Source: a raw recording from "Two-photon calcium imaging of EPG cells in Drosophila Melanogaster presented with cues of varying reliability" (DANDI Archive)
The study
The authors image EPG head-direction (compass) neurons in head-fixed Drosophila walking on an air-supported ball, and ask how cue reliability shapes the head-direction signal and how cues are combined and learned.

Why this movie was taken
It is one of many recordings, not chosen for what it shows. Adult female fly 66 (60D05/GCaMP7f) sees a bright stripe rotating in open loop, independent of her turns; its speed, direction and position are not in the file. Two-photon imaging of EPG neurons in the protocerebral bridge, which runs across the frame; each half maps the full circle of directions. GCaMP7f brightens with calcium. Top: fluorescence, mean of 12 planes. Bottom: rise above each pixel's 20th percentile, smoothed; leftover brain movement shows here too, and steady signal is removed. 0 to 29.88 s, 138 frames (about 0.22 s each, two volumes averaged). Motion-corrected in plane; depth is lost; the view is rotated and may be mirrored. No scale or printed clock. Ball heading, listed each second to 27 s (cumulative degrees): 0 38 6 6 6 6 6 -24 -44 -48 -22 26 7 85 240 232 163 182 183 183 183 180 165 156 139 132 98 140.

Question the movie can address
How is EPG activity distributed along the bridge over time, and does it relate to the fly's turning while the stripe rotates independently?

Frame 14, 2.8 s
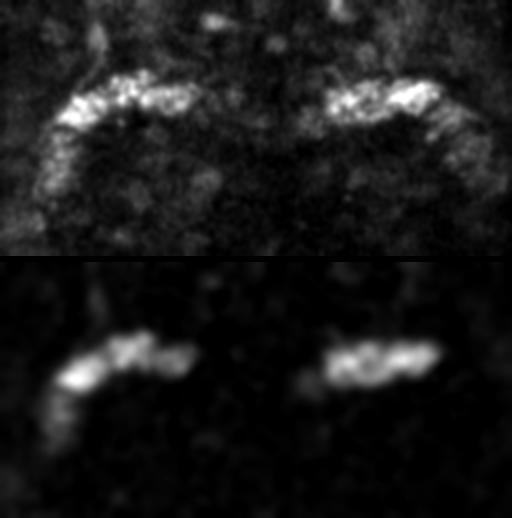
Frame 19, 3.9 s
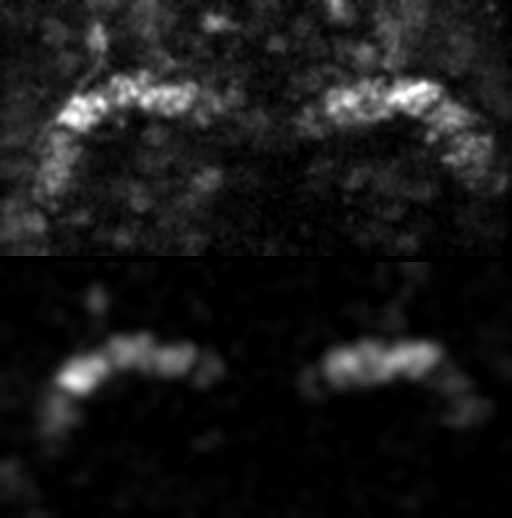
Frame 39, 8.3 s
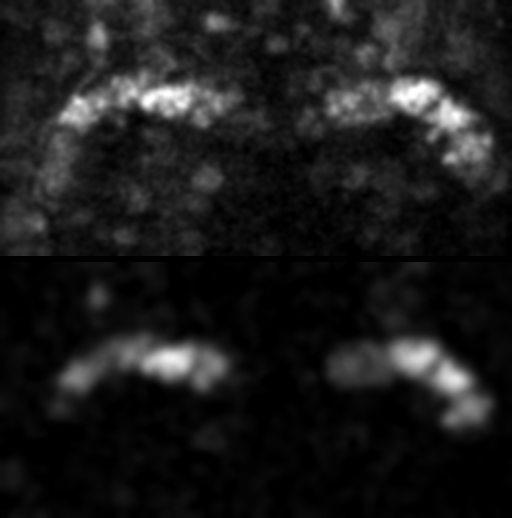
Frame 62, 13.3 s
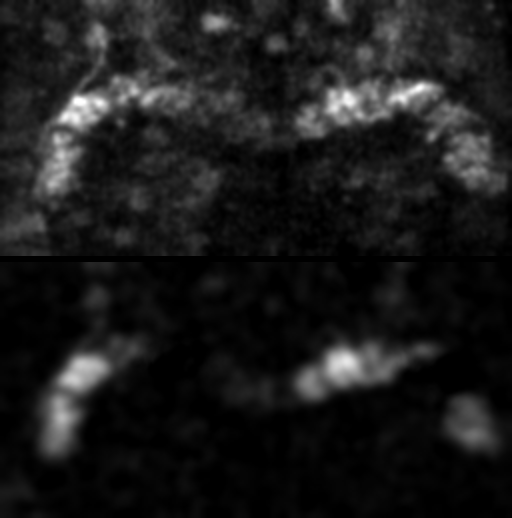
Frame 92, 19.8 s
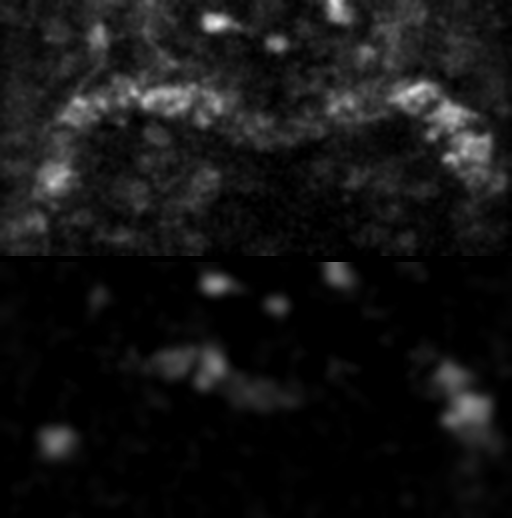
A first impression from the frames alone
The bump makes two nearly complete one-way laps, each lasting about one rhythm period. My summary said the bump is pulled back and forth instead of carried round. The sheets show an exception. From 5.9 s (A outer arm, B inner) it passes 6.8, 7.6 and 8.3 s in order to 9.4 s (A inner to midline, B outer tip). From 13.3 s it passes 14.4, 15.3 and 16.1 s in the same order to 17.0 s. Each run crosses most of a half, always forward, in about 3.5-4 s, close to the 3.9 s rhythm. Sampled heading falls during both (6 to -48 degrees over 6-9 s; 240 to 182 over 14-17 s), but only by about 55 degrees, far less than the lap. Inference: a stripe circling about every 3.9 s may carry the bump when the fly's turn agrees in direction, and lose it when she stops or turns the other way (9-11 s rising heading, bump goes back). Capture would then depend on agreement between cues. Two laps are few.

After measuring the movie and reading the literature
Fly's compass signal partly follows a circling stripe
In one 30-second recording the fly's internal compass signal twice sweeps about two-thirds to three-quarters of a circle in one direction, probably pulled by a stripe circling about every four seconds, and shorter similar sweeps in the same recording happen while she is hardly turning.

Two decisive tests cannot be run: the stripe's position is not in the file, and heading is sampled once a second. The cause of the sweeps is therefore inferred.

EPG neurons hold the fly's sense of direction as a bump of activity, repeated in each half of the protocerebral bridge. The first reader saw two nearly complete one-way laps and proposed that a circling stripe captures the bump only when the fly's turn agrees.

Both runs are there, 2 of 2, but they cover 267 and 245 degrees, about two-thirds to three-quarters of a circle. Averaging 12 planes and subtracting a baseline did not make them: they persist under five normalisations and in each half alone (253-288 and 228-265 degrees), and residual image shift is negligible. Depth movement was averaged out and cannot be checked. The excerpt is 30 s, so about seven stripe cycles at 90 degrees per second.

A stripe at 90 degrees per second, a protocol speed, is likely. Bump phase has power at +90 (p<0.001) and not clearly at -90 (p=0.14), though the largest peak over all frequencies has p=0.15. Two of four other open-loop movies show power near a protocol speed with a favoured direction, one is undecided and one unusable.

Agreement does not seem to be required. In this movie the bump moves 134 degrees forward with heading flat, and 129 degrees in another stretch that follows an agreeing turn. In fly 63, with heading flat for 9 s, the dim bump advances near 60 degrees per second. Letting the pull depend on agreement improved no fit in 4 of 4 movies. That test would catch gating at twice the fitted pull 91% of the time, but gating equal to it only 30%. Locking to a 90 degree-per-second clock leans towards agreement (0.69 against 0.27, p=0.056). Strong gating is disfavoured; weak gating stays open.

The best account is additive: the stripe pulls and turns help or hinder. Mean bump velocity was +39, +16 and -30 degrees per second in agreeing, still and opposing frames, with wide spread. Against it, the fitted turning gain is only 0.14 and fly 64 shows the opposite sign. A stripe unseen behind the fly could also explain partial sweeps.

The phenomenon is in print. PMC9729112 reports that the bump follows a rotating bar but often inaccurately, probably through conflict with self-motion. The source paper plots responses to this stimulus in Extended Data Fig. 7, which I could not see. What remains is a split by turn direction, with no positive result here.

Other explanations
1. Agreement-gated capture (first reader), about 10%. For: phase locking to a 90 deg/s clock 0.69, 0.43, 0.27 for agree, still, oppose, shift p=0.056; constant-pull simulation matches it in 10% of runs. Against: interaction p=0.90 in main, 0.21-0.64 in three others; fitted pull 0.81, 1.59, 2.14 rad/s, not strongest with agreement; sweeps without turning. Power of the interaction test: 30% if gated pull equals the fitted mean, 91% at twice that, 100% at three times. Strong gating is disfavoured; weak gating is not excluded.

2. Stripe effective over only part of the circle (for example unseen behind the fly), about 12%. Fits partial sweeps and returns; untestable without stripe position.

3. Self-motion alone, about 6%. For: sign fits in main. Against: +134 deg with heading change -1, +267 for a 53 deg turn. 1 Hz sampling could hide brief turns that cancel.

4. Spontaneous wandering, about 5%. For: p=0.15 over all frequencies. Against: p<0.001 at +90.

5. Processing artefact, about 2%. Motion residual at most 0.6 px after the first frame; no repeated frames; same runs with 5 normalisations and each half alone.

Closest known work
Nearest: PMC9729112 (opened). Same driver and indicator (60D05, jGCaMP7f), bar rotated in open loop at about 18 deg/s. The bump rotated in sync at the outset of a typical experiment, but 'often' did not track accurately, 'probably because the imposed rotation of the cue conflicts with the fly's internal self-motion signals'. Same phenomenon and explanation. Left over: faster stripe, and a split by turn direction, which I did not see in the passages read; here that split gives no positive result.

PMC12321575 (opened): source, same stimulus. PMC5440168 (opened): turn signals move the EPG bump; no open-loop stripe capture in the passages read. PMC11365315 (opened): model combining self-motion and a moving cue, no new recordings. PMC4704792 could not be opened.

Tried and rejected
- Interaction of agreement and pull: null in 4 of 4 movies; power 30%, 91%, 100% for gated pull of 1, 2, 3 times the fitted mean.
- Locking by agreement: shift p=0.056 main; 0.24-0.50 elsewhere.
- Free-frequency peak in main: p=0.15.
- Pull regression for stripe direction: unreliable (fly 63 preferred -65 while sweeps ran forward), so direction comes from rotary power.
- Segment at 22.68-26.83 s as a long forward run: extent 123-396 deg by variant, not relied on.
- Positive control for turn sign: closed-loop correlation only 0.36, fly 64 opposite sign.
- Fly 65: halves differ by 48 deg, dropped.
- Display, averaging and motion as source of the runs: rejected.

